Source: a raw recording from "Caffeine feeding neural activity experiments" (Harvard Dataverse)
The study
Five starved, tethered adult female Drosophila were imaged in 4-min trials before, during and after drinking sucrose alone (one fly) or sucrose with 8 or 40 mg/ml caffeine, to follow axon activity between brain and nerve cord alongside behaviour. Trials of one fly are repeated measures.

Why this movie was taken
It is a late post-feeding trial of the only sucrose-only control fly (8 mg/ml sucrose, no caffeine), starting 36.0 min after its feeding trial began. The fly, starved 21-23 h, is on an air-supported ball; no stimulus is listed. All neurons express GCaMP6f and tdTomato. Top left: two-photon cross-section of the cervical connective, dorsal up (inferred), GCaMP6f green (calcium), tdTomato magenta (anatomy), not motion-corrected; axons appear as ellipses, the paired giant fibres at the dorsal midline. About 0.48 µm/px across, 0.5 vertically (inferred). Top right: motion-corrected GCaMP dF/F, black 0 or less, blue 40%, red 100%, orange 200%, yellow 300%, white 400% or more; F0 from this trial's dim frames, background masked; residual motion can mimic signal, mainly at edges. Bottom: side camera, head right, scale unknown. 243 frames, 0.986 s each (0-239.5 s), each averaging 16 scans; fast leg or ball motion blurs.

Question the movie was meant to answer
What calcium activity, if any, occurs in the connective long after sucrose-only feeding, where and when, and how does it relate to the fly's behaviour?

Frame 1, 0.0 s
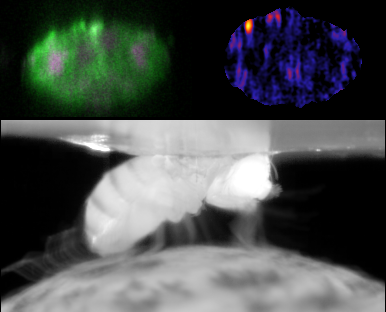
The cervical connective is the fly's neck cable: descending axons carry commands from brain to nerve cord, and ascending axons return information about limb movement and body state. Spikes open calcium channels, so GCaMP6f brightens in active axons, while tdTomato marks anatomy independently of calcium. In cross-section the paired giant fibres, known from other work to drive escape, appear as large, GCaMP-poor profiles flanking the dorsal midline. This sucrose-only fly, about 36 min after feeding began, tests what activity persists without caffeine, and whether it follows movement or appears independently of it, as a signal tied to internal state might.

The fly is already moving, but not simply walking: its legs smear into several positions within one averaged second and the ball's markings are blurred, while the abdomen is bent downward and a hind leg sweeps out behind it, so it may be stepping, pushing or grooming. Because the abdomen is bent, its rounded outline says little about a recent meal. Activity in the connective is sparse. One dorsolateral spot reaches roughly 200–300% dF/F, with weaker foci near 100% beside the dorsal midline and fainter ones in the centre and along the lateral margins, and the giant fibres show no clear signal. One frame cannot tie these axons to a movement, and the spots at the edge could partly reflect residual motion.

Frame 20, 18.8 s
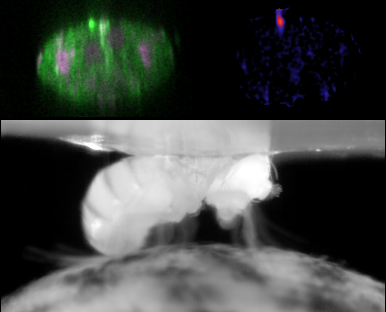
The fly settles into a curled posture and then adds a feeding-type movement: its abdomen stays bent under it from about 4 s, and from about 9 s its hind legs repeatedly sweep out behind and its proboscis, tucked until then, is lowered and stays at least partly out through 18.8 s. The legs and ball keep moving throughout.

Activity in the connective narrows to one dorsal axon as this happens. Around 2 s, with the abdomen briefly straighter, both dorsolateral and both ventrolateral sides are active; they fade by about 10 s although the legs still move, which weakens a link between the dorsolateral axon and leg movement in general. An axon or small bundle just off the dorsal midline is already near 200% at 2 s, dips, returns to about 200% at 9–13 s, drops to about 40% by 17.8 s and recovers to about 150% at 18.8 s. A compact GCaMP spot without matching tdTomato favours calcium over tissue motion.

Proboscis motor neurons lie in the brain, so this axon probably carries a related posture, stepping or ascending signal rather than driving the proboscis directly. It fires several seconds before the proboscis comes out and dips while it is still out, so the two are loosely coupled. No clear giant-fibre response appears.

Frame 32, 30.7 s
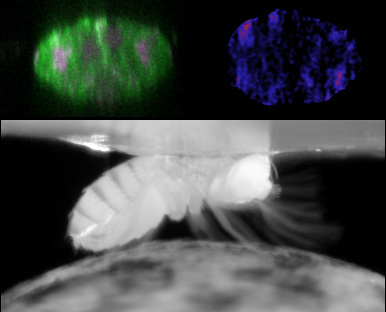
The fly briefly stops, then switches from a proboscis-out, curled posture to walking broken by two short pauses. At 20.8 s its legs and the ball are sharp, yet the proboscis is still lowered and the abdomen still curled. By 22.8 s the proboscis is tucked away, the abdomen has straightened, and the forelegs sweep ahead of the head. The ball nearly stops at 24.7 s, and at 27.7 s the fly stands with its proboscis lowered again, withdrawing it as walking resumes at 28.7 s.

The axon off the dorsal midline is still above 100% at 19.8 s, as the ball slows, and silent at 20.8 s, before the proboscis retracts or the abdomen uncurls. Its firing probably stopped with the movement, since GCaMP6f can decay that quickly, which argues against a signal for held posture.

Walking then comes with weak, widespread dF/F, with foci near 80% at 30.7 s on one dorsolateral margin and the opposite ventrolateral side. It nearly vanishes at both pauses and is still low in the first second of renewed walking at 28.7 s, so it seems to follow movement with a short delay. Walking-related axons, known from other work, could contribute, as could residual motion, especially at the edges.

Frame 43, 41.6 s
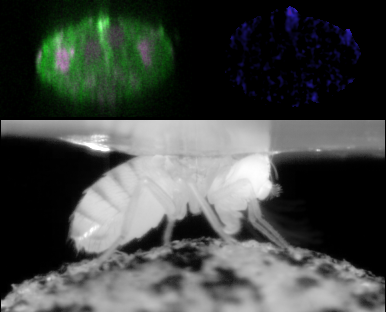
The fly walks with one near-stop and then halts with its proboscis lowered, and most connective activity falls with each loss of movement. At 32.7–33.7 s the ball is nearly still while the forelegs keep sweeping; fast walking returns and lasts through 40.6 s. By 41.6 s the legs and ball are sharp, apart from a faint foreleg trace from earlier in the averaged second.

The weak, widespread dF/F drops during the near-stop and returns with faster motion. This strengthens the walking link, though tissue motion falls at rest too. At 39.6 s the abdomen sweeps into a brief curl, and both dorsolateral margins and the axon off the dorsal midline reach roughly 100–200%; by 40.6 s the abdomen is straight again and these foci have weakened. They could be posture-related activity or a motion artefact at the edges.

At rest a different profile, closer to the midline, stays modestly active at about 50%, with the proboscis out and the abdomen straight. It was weakly raised during the rest at 20.8 s too, but also during walking around 23–27 s, so it does not simply mark pausing or proboscis extension. The giant fibres show no clear response.

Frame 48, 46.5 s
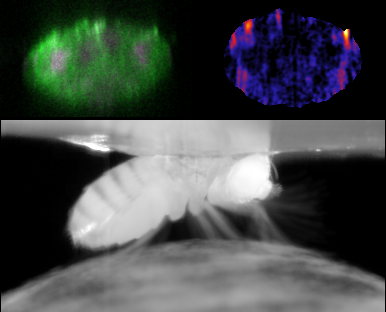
The fly ends its pause and walks fast again, and activity returns on both sides of the connective. Through 42.6 s it stands with its proboscis lowered; a foreleg begins to blur at 43.5 s, legs and ball are moving fast by 44.5 s, and the proboscis is tucked away by 45.5 s.

One dorsolateral focus rises at 42.6 s, before visible stepping, then climbs to about 300% during walking. A compact GCaMP spot without matching tdTomato supports calcium, so this axon may carry a descending command or preparatory signal, though its edge position still allows an artefact.

The opposite dorsolateral margin, both ventrolateral sides and an axon off the dorsal midline follow, strengthening through 46.5 s. This roughly paired build-up under sustained walking strengthens the locomotion link, with ascending leg feedback a possible source, although the connective also shifts sideways. The pause-associated midline profile fades as walking starts, consistent with a resting or proboscis-out signal. The giant fibres show no clear response.

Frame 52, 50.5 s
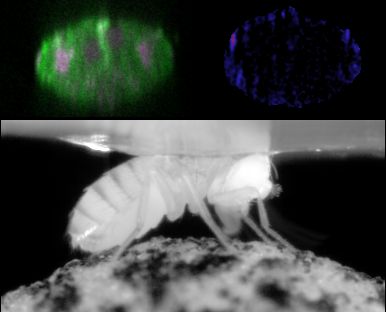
The fly walks through 49.5 s and then stops, and nearly all connective activity collapses within a second. By 50.5 s its legs and the ball are sharp, with only a faint trace of foreleg movement, and the proboscis is lowered again. This repeats the earlier pairing of pausing with proboscis lowering.

During walking, both dorsolateral margins and the ventrolateral sides stay active, then fall together at the stop, leaving one dorsolateral edge near 100%. GCaMP6f decays quickly enough for this to mean firing ended, probably as walking drive and leg feedback ceased, although tissue motion also ended. The axon off the dorsal midline differs: it peaks around 200% at 47.5–48.5 s and fades by 49.5 s while the legs still move, so it may track some part of walking rather than walking itself.

The dorsal-midline profile is bright in raw GCaMP at rest but shows little dF/F, so that brightness is probably baseline, weakening my earlier idea of a pause- or proboscis-related signal. The giant fibres show no clear response.

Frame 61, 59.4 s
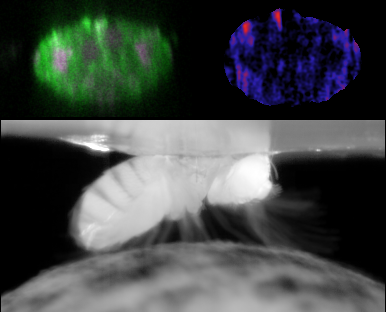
The fly makes two short walks separated by a rest, and connective activity again trails its movement. It walks at 51.5–52.5 s; by 53.4 s the planted mid and hind legs and the ball look nearly still while the forelegs still sweep ahead of the head with the proboscis tucked. An axon off the dorsal midline and both dorsolateral margins are then at roughly 100–200%. The dorsolateral foci were already up during the walking a second earlier, so they may be carrying over. The off-midline axon was nearly silent at 52.5 s, when the forelegs swept farthest, and lights again in fast walking at 58.4–59.4 s, so it does not simply track foreleg movement.

At rest with the proboscis lowered (55.4–56.4 s), the connective is almost silent except for one dorsolateral spot near 100%, which rises toward 200% as the legs start at 57.4 s and weakens by 59.4 s. It is bright while the fly is still, with more GCaMP but not more tdTomato than at later-moving moments, so calcium is likely; it could be a preparatory signal or one that outlasts the preceding bout, though its edge position still allows an artefact.

The ball already turns at 51.5 and 57.4 s with little other dF/F, so the widespread signal lags movement onset. The giant fibres show no clear response.

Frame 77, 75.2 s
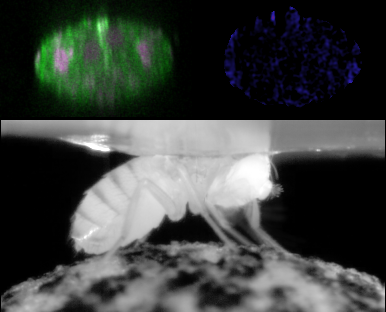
The fly walks in several short bouts separated by pauses at 61.4–62.3, 66.3 and 74.2–75.2 s, and different axons follow the bouts with different timing. In fast walking at 59.4–60.4 and 63.3–64.3 s, both dorsolateral margins, the ventrolateral sides and the axon off the dorsal midline are active.

The off-midline axon runs about a second late: still near 100% at 61.4 s when the ball has already stopped, silent at 66.3 s and in the first second of the next bout at 67.3 s, then near 100% in fast walking at 68.3–69.3 s. It falls silent as the ball slows at 70.3 s and stays weak when walking speeds up at 71–73 s, including at 71.3 s when the abdomen curls briefly. Neither walking speed nor a brief curl is therefore enough to drive it, and foreleg sweeping, present throughout, does not explain it.

The outermost dorsolateral foci on both sides behave differently: at 62.3 and 66.3 s they persist at roughly 50–110% while the rest goes quiet, and they are almost gone by 75.2 s. They may be slower to stop firing or to clear calcium after a bout, rather than marking rest itself. The giant fibres show no clear response.

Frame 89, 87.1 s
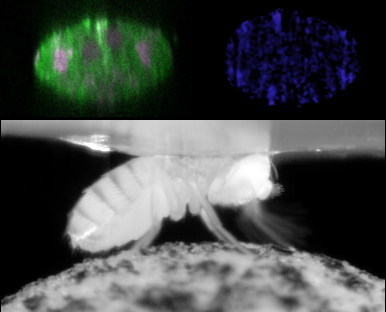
The fly goes from rest through a short burst of walking into sustained foreleg movement, and the active axons change with it. At 77.2 s it stands with the proboscis lowered and the connective nearly silent, apart from its edges. At 79.2 s the ball and legs blur, and the axon off the dorsal midline rises to about 80%, with a matching raw GCaMP spot.

From 81.2 to 85.1 s the forelegs sweep rapidly ahead of the head while the mid legs and ball stay nearly still, probably foreleg rubbing, head grooming or reaching. The off-midline axon goes quiet, so foreleg movement does not drive it. Two ventral foci instead emerge at 82.2 s, about a second after the sweeping starts, and the stronger climbs to about 80% by 84–85 s. With the body largely planted, calcium is plausible, perhaps in foreleg command or feedback axons; indicator rise time could account for part of the delay.

A one-second burst of fast walking at 86.1 s brings weak widespread dF/F. By 87.1 s the ball has stopped again, the forelegs sweep lower, the ventral foci weaken, and the off-midline axon partly returns amid diffuse signal. The giant fibres show no clear response.

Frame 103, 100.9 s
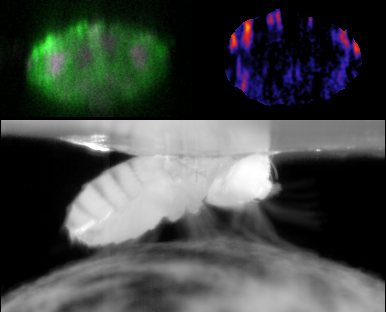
The fly starts and stops once, then settles into sustained fast walking, and connective activity follows. At 89.1 s, as legs and ball blur, both dorsolateral margins, the ventrolateral sides and axons on the dorsal side reach roughly 100–150%. At 92.0 s the fly stands, apart from slight foreleg motion, with its proboscis lowered, and the connective is almost silent.

When walking resumes at 94.0 s, one dorsolateral focus is already near 250–300% while the opposite margin is weak; both are strong by 96.0 s and stay so. This is the side opposite to the early riser at 42.6 s, and it rises with the first visible stepping rather than before it, so it looks like early recruitment and not preparation. Raw GCaMP brightens there without matching tdTomato, so calcium is likely. The connective is displaced and blurred at 94.0 and 100.9 s, so some edge signal may be artefact.

The axon off the dorsal midline is active at 95.0–96.0 and 100.9 s but weak at 99.0 s despite fast walking, so whole-body vigour alone does not explain it; its activity with a fairly straight abdomen also weakens my abdominal link. The giant fibres show no clear response.

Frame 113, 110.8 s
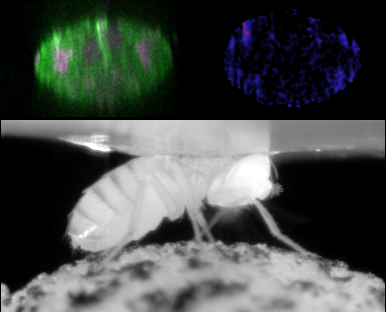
The fly slows from fast walking, restarts and then stops, and the connective's activity follows with a delay. By 102.9 s most legs and the ball are sharper and the dorsolateral foci have weakened. At 103.9 s the strong foci are gone, leaving only weak diffuse dF/F, although the forelegs still sweep and the ball still turns slowly; the proboscis comes out here during movement. Foreleg movement alone therefore does not sustain the lateral activity.

The ball is fast again by 104.9 s and the proboscis is withdrawn by 105.9 s, but dF/F stays low. Both dorsolateral margins and both ventrolateral sides climb to about 70–100% only by 107.9 s, although the ball slows briefly at 106.9 s. This supports the earlier lag and argues against motion artefact as the whole explanation. Leg feedback or a walking state that builds up could explain it, with indicator rise time adding some delay. The axon off the dorsal midline stays quiet in this bout, so walking does not always recruit it.

At 110.8 s the fly stands and only one dorsolateral spot persists, fading at about 70%. The proboscis is not clearly lowered at this moment, so extension does not begin with the stop itself. The giant fibres show no clear response.

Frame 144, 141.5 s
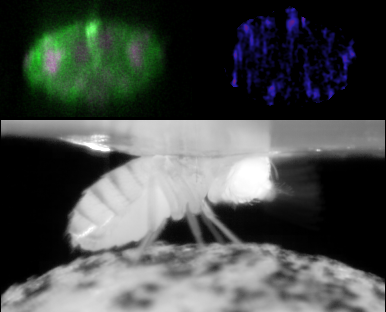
The fly cycles through a rest, slow movement with the proboscis out, another rest, fast walking and high foreleg reaching, and different axons follow each. It stands with the proboscis lowered and a silent connective at about 112–114 s, and low foreleg sweeps at 115.8 s bring little dF/F even though the ball turns. At 117.8 s, with the proboscis fully out and the legs stepping, two small dorsal foci reach roughly 150%, on either side of the position of the off-midline axon, perhaps axons tied to this slow, proboscis-out stepping.

One dorsolateral edge spot behaves unlike the rest: it stays near 100% through the rests at 119.8–120.8 and 132.6–134.6 s as well as through walking between them. GCaMP is raised there without a tdTomato change, so it may be a slow signal not tied to movement, although a structure shifting at the margin remains possible.

At 126.7–128.7 and 141.5 s the forelegs sweep high ahead of the head, with the proboscis tucked and the body largely planted, and ventral foci return at about 50–80%, as at 85 s. This supports foreleg command or feedback axons. The off-midline axon reaches about 150% in fast walking at 137.6–138.6 s and then stops, while the profile nearest the midline rises to about 100% at 139.6–140.6 s and is declining at 141.5 s, so these are two separate axons. The giant fibres show no clear response.

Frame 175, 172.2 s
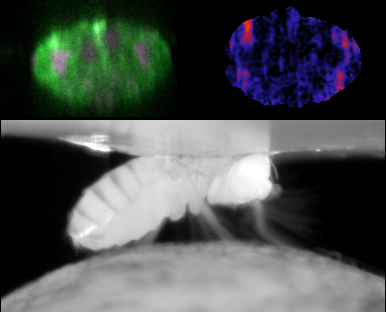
The fly cycles through rests and three walking bouts, and lateral activity builds, outlasts and fades with each. It rests until about 145 s. At 146.5 s, with the ball fully blurred, one dorsolateral focus and the axon off the dorsal midline are active but the ventrolateral sides are still weak; by 149.5–150.4 s both dorsolateral and both ventrolateral sides reach roughly 100–200%. At 151.4 s the fly stands with its proboscis lowered, and the outer dorsolateral spots, still near 100%, fade over the next second.

At 156.4 and 162.3 s the ball has slowed, yet one dorsolateral focus and the opposite ventrolateral side remain at about 70–90%. Both moments directly follow faster walking, at 155.4 and 161.3 s, with similar activity, so this is probably decaying calcium or a drive that outlasts stepping rather than activity of slow foreleg movement. The off-midline axon reaches about 100% at 160–161 s and again at 169.3 s, but is quiet at 172.2 s, so walking recruits it inconsistently.

At 164.3 s one dorsolateral focus flashes above 200% for a single frame while the ball is nearly still, with no obvious trigger. At 167.3–168.3 s the forelegs sweep high again and ventral foci return at about 50–80%, as strongly as before, which supports the foreleg link. By 172.2 s fast walking again lights both lateral sides. The giant fibres show no clear response.

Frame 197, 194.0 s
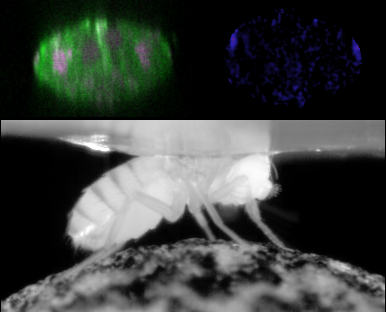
The fly walks, breaks off for high foreleg reaching, walks again and then stops, and neighbouring dorsal axons take turns. At 174.2 s the lateral walking foci fall although legs and ball still move fast, and the profile off the dorsal midline reaches about 120%. By 176.2 s it has faded and the profile nearest the midline has risen to about 80–100%, staying there at 179.1 s. Firing at different times within one bout, they are two separate axons.

From 180.1 to 182.1 s the ball and planted legs are nearly still while the forelegs sweep high ahead of the head, and ventral foci return at about 60–70%, repeating the earlier foreleg pattern. One dorsolateral focus flashes to more than 200% for a single frame at 182.1 s, just before walking resumes, so it may lead the bout. Both ventrolateral sides and both dorsolateral margins then build up and peak at about 186 s at roughly 100–200%.

At 190.0–191.0 s the abdomen bends down and the off-midline profile reaches about 100%. This resembles 39.6 s and revives a possible abdominal or postural link, though the axon was also active with a straight abdomen at 174.2 s, and the connective is blurred. By 194.0 s the fly stands, apart from a faint foreleg trace, and only weak edge signal remains. The giant fibres show no clear response.

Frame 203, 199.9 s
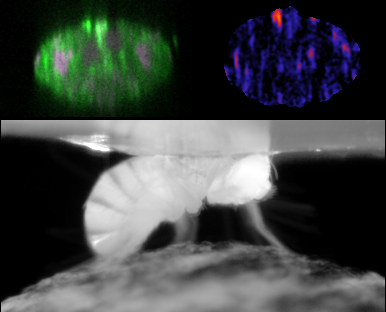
The fly ends its rest with a burst of movement and then a strong abdominal curl, and a specific dorsal axon becomes active with the curl. From 195.0 to 196.9 s it mostly stands, with a hindleg repositioning and the proboscis apparently lowered, while the connective is nearly silent. The proboscis is clearly out as stepping begins at 197.9 s.

At 198.9 s the legs and ball are fully blurred, yet dF/F is only weak and streaky, repeating the lag after movement onset. By 199.9 s the abdomen is tightly curled and the profile farther off the dorsal midline reaches about 200%, with a compact raw GCaMP spot. After 39.6 and 190.0 s, this strengthens the abdominal link: the axon may carry a bending command or abdominal feedback. The silent, still-curled state at 20.8 s suggests it signals active bending rather than held posture.

Lateral foci and one beside a giant fibre reach only about 100%, where motion may contribute. The giant fibres show no clear response.

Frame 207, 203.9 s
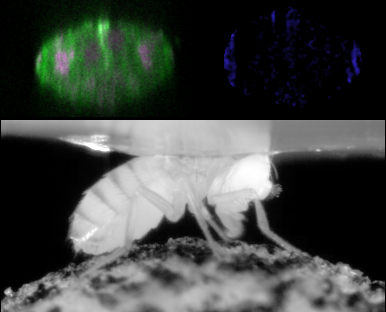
The fly releases its abdominal curl, then stops walking, and the axon farther off the dorsal midline declines through both steps. At 200.9 s the curl is held during fast movement and this axon stays near 200%. By 201.9 s the abdomen has largely straightened and dF/F has fallen toward 100%, although the legs and ball are still blurred; it is weaker but present at 202.9 s, and gone at 203.9 s, once the fly stands.

Uncurling brings no new rise, so a signal for any abdominal movement is unlikely. The drop on uncurling suits a bending command or feedback from the flexed abdomen, but the same axon has fired as strongly with a straight abdomen in fast walking, as at 137.6 and 150.4 s, so the curl is not required. Its silence in the still, curled fly at 20.8 s and its loss at this stop suggest that movement is required, with the curl adding to it.

At 202.9 s the forelegs still sweep while the ball slows and weak lateral foci remain. By 203.9 s the fly stands with its proboscis lowered, and only faint lateral edge signal persists, possibly from tissue shift. The neighbouring profile nearest the midline stays bright in raw GCaMP while the off-midline spot has vanished, supporting two separate axons.

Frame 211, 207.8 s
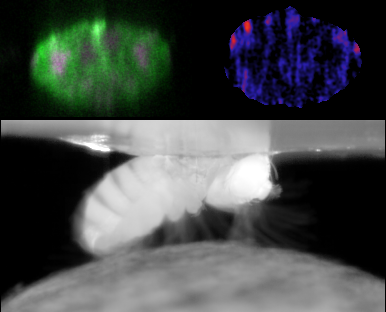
The fly leaves its rest for fast walking, and its lateral axons are again recruited just after movement begins. At 204.9 s the forelegs start to blur with the proboscis still lowered, and the connective is almost silent. By 205.9 s the ball is fully blurred and the proboscis tucked, but dF/F is only weak and diffuse. Distinct foci appear at 206.8 s and persist at 207.8 s: one dorsolateral side reaches roughly 100–200%, the opposite margin and one ventrolateral side about 100%.

The delay of about a second fits leg feedback or a walking state that builds up, plus indicator rise time. The foci hold their places while the raw connective shifts, and GCaMP brightens dorsolaterally without matching tdTomato, so calcium is likely, although edge motion may add to it. The uneven sides could reflect asymmetric drive, as in turning.

The abdomen rounds and blurs from 206.8 s, yet a small dorsal spot off the midline reaches at most about 100%. If this is the curl-linked axon, it probably needs stronger bending. The giant fibres show no clear response.

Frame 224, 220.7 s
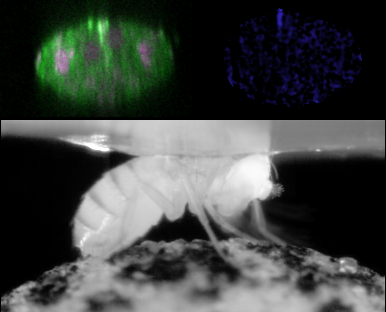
The fly switches from walking to a curled posture with its hind legs swept behind it, then rests, and connective activity narrows from many lateral axons to one dorsal axon. At 209.8 s, during walking, both outer dorsolateral margins reach more than 100%. They have faded by 213.8 s and stay low through 219.7 s although the ball keeps turning, so movement alone does not drive them. Meanwhile the abdomen curls, the proboscis comes out and the hind legs blur behind the abdomen, much like the combination at 18.8 s. The fly could be grooming its abdomen, pushing the ball, or reaching back to step backward; the averaged ball motion does not give direction.

The axon farther off the dorsal midline is silent at 213.8 s despite the curl, reaches 100–200% at 215.8–216.7 s with a compact raw GCaMP spot, weakens at 218.7 s and rises again at 219.7 s as the abdomen begins to straighten. It was also active at 209.8 s with the abdomen fairly straight, so I should loosen my curl-command reading: it may signal intermittent abdominal or hindleg effort, or a stepping pattern that includes both. At 220.7 s the fly stands with its abdomen straighter, leaving only a weak streak there, probably decaying calcium. The giant fibres show no clear response.

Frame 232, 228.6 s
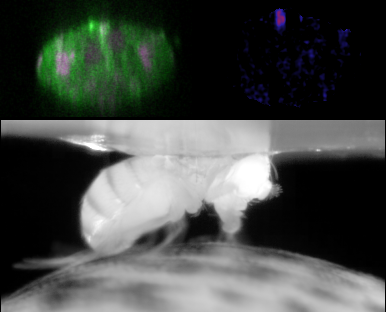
The fly makes two short walks separated by a brief pause, then passes into the curled, proboscis-out, hind-legs-back pattern seen at 18.8 and 216.7 s, and the axon farther off the dorsal midline is again active with it. During fast walking at 221.7 and 225.6 s, dF/F is only weak and widespread, and it nearly vanishes as the fly stands at 223.7 s, fitting the lag at movement onset.

By 227.6 s the abdomen rounds and the hind legs begin to blur behind it. The off-midline axon is already near 100% while the proboscis is tucked, so proboscis extension does not trigger it. At 228.6 s the proboscis is fully out, the hind legs trail behind the abdomen and the lateral foci have faded although the ball still turns, yet this axon stays at roughly 100–200%. It brightens in raw GCaMP while its midline neighbour dims, favouring calcium over tissue motion.

This recurrence supports abdominal or hindleg effort, perhaps grooming or pushing, as a command or ascending feedback. The giant fibres show no clear response.

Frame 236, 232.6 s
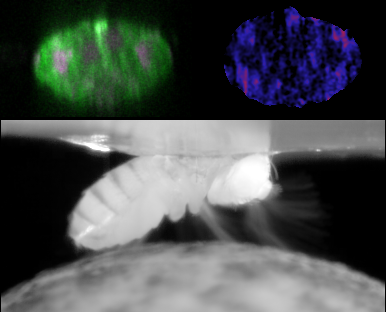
The fly leaves the curled, hind-legs-back posture for high foreleg reaching and then faster walking, and active axons shift from dorsal to ventral to lateral. At 229.6 s the abdomen is still curled with a hind leg trailing, and the axon off the dorsal midline peaks at about 200%, even as the forelegs begin sweeping. By 230.6 s the abdomen has straightened, the proboscis is tucked, and this axon is nearly silent. That abrupt stop strengthens its link to the curled, hind-legs-back movement and argues against foreleg drive.

As the forelegs sweep high at 230.6–231.6 s, with the ball turning only slowly, a weak ventral pair appears at roughly half to full strength of the earlier episodes. This repeats 85, 127 and 181 s, supporting foreleg command or feedback axons.

By 232.6 s the ball blurs fully and one dorsolateral margin and the opposite ventrolateral side reach about 100% amid diffuse dF/F, probably walking-related, though tissue motion may contribute. The giant fibres show no clear response.

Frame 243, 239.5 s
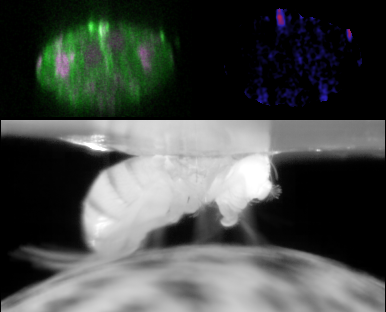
The fly goes from foreleg sweeping and walking into another curled, proboscis-out, hind-legs-back bout, and activity passes from paired lateral axons to the axon off the dorsal midline. From 233.6 to 236.6 s, both dorsolateral margins and both ventrolateral sides are active at about 100%, fitting walking drive or leg feedback, and the off-midline axon is moderately active too, although the abdomen is mostly straight. By 237.5 s all of these have largely fallen although the ball still turns.

The abdomen is already curled and a hind leg trails at 237.5 s, and the proboscis is fully out by 238.5 s, yet the off-midline axon is silent in both frames and returns, at about 100%, only at 239.5 s as the hind-leg sweep grows, with a compact raw GCaMP spot. This repeats the delay after 213.8 s: posture alone is not enough, and sustained abdominal or hindleg effort, or its feedback, is likelier. A small dorsolateral edge spot could be shifting tissue.

The trial thus ends with activity mostly tied to behaviour and no clear giant-fibre response. The only candidate for a signal independent of movement is the dorsolateral edge spot that stayed raised through rests around 55 and 120–135 s, and dF/F could miss a steady one.

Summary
The neck connective links brain and nerve cord: descending axons carry commands, ascending axons return limb and body signals, and spiking raises calcium and thus GCaMP6f. Over four minutes the fly cycled through walking, rests, foreleg reaching and curled bouts, and different axons followed each. Walking recruited dorsolateral and ventrolateral axons on both sides (46.5, 89.1, 149.5, 172.2, 186.1 s), building up over about a second and sometimes one side first. Most activity collapsed within a second of stopping (50.5, 92.0, 203.9 s), though the outermost dorsolateral axons could linger (62.3, 66.3, 151.4 s). High foreleg reaching repeatedly brought ventral foci at about 50–80% (82–85, 126.7–128.7, 141.5, 167–168, 181–182 s; weaker at 230.6–231.6 s). An axon off the dorsal midline fired at roughly 100–200% in curled, hind-legs-back bouts, almost alone (9–13, 216.7, 229.6 s), but also in some straight-abdomen walking (47.5, 60.4, 137.6, 150.4 s); a separate profile nearest the midline fired at other times (139.6, 176–179 s). The giant fibres showed no clear response.

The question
Partly answered. About 36–40 minutes after feeding began, the connective was still active, but in brief, localised episodes mostly tied to behaviour: lateral axons with walking, ventral axons with foreleg reaching, an off-midline axon with curled bouts and some walking, and near silence at rest. I saw no sustained or widespread rise independent of movement. One small dorsolateral edge spot stayed near 100% through rests around 55 and 120–135 s, but its edge position leaves artefact possible. dF/F is measured against this trial's own dim frames, so a steady state signal would be hidden. Axon identities are unknown, and one trial of one fly cannot show what sucrose or lack of caffeine contributes, although the same fly's 15-minute trial showed the same walking and foreleg patterns.

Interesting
First, the off-midline axon was more active when the abdomen was curled (mean about 70%) than in other movement (40%) or rest (5%), yet it lagged the posture (213.8 to 215.8 s, 237.5 to 239.5 s) and was silent in a still, curled fly (20.8 s). It may report or command abdominal or hindleg effort, or a stepping mode such as backward walking or ball pushing. High confidence that it needs movement, moderate in the curl association, low in direction. Test: ball direction and abdominal tracking, then sparse driver lines with optogenetic activation and silencing.

Second, after the fly started moving, dF/F averaged under half its eventual rise in the first second and most of it by the next; the outermost dorsolateral axons were slowest. This suits leg feedback or a slowly building walking state; many ascending neurons encode walking in other flies (PMC10076225). Moderate confidence in the lag, since averaging and indicator kinetics blur timing. One edge axon rose before stepping at 42.6 s, but it also stayed raised through whole rests, so a preparatory role is weak. Test: faster imaging with ball velocity and turning, with leg proprioceptors silenced.

Third, the fly often lowers its proboscis at rests with no food in view (27.7, 55.4, 203.9 s). Spontaneous extensions are common in resting flies (PMC10076225), and this could be residual feeding drive, rest-related extension or relaxation. Moderate confidence in the pattern, low in the cause. Test: score extensions in fed, starved and caffeine-fed flies.

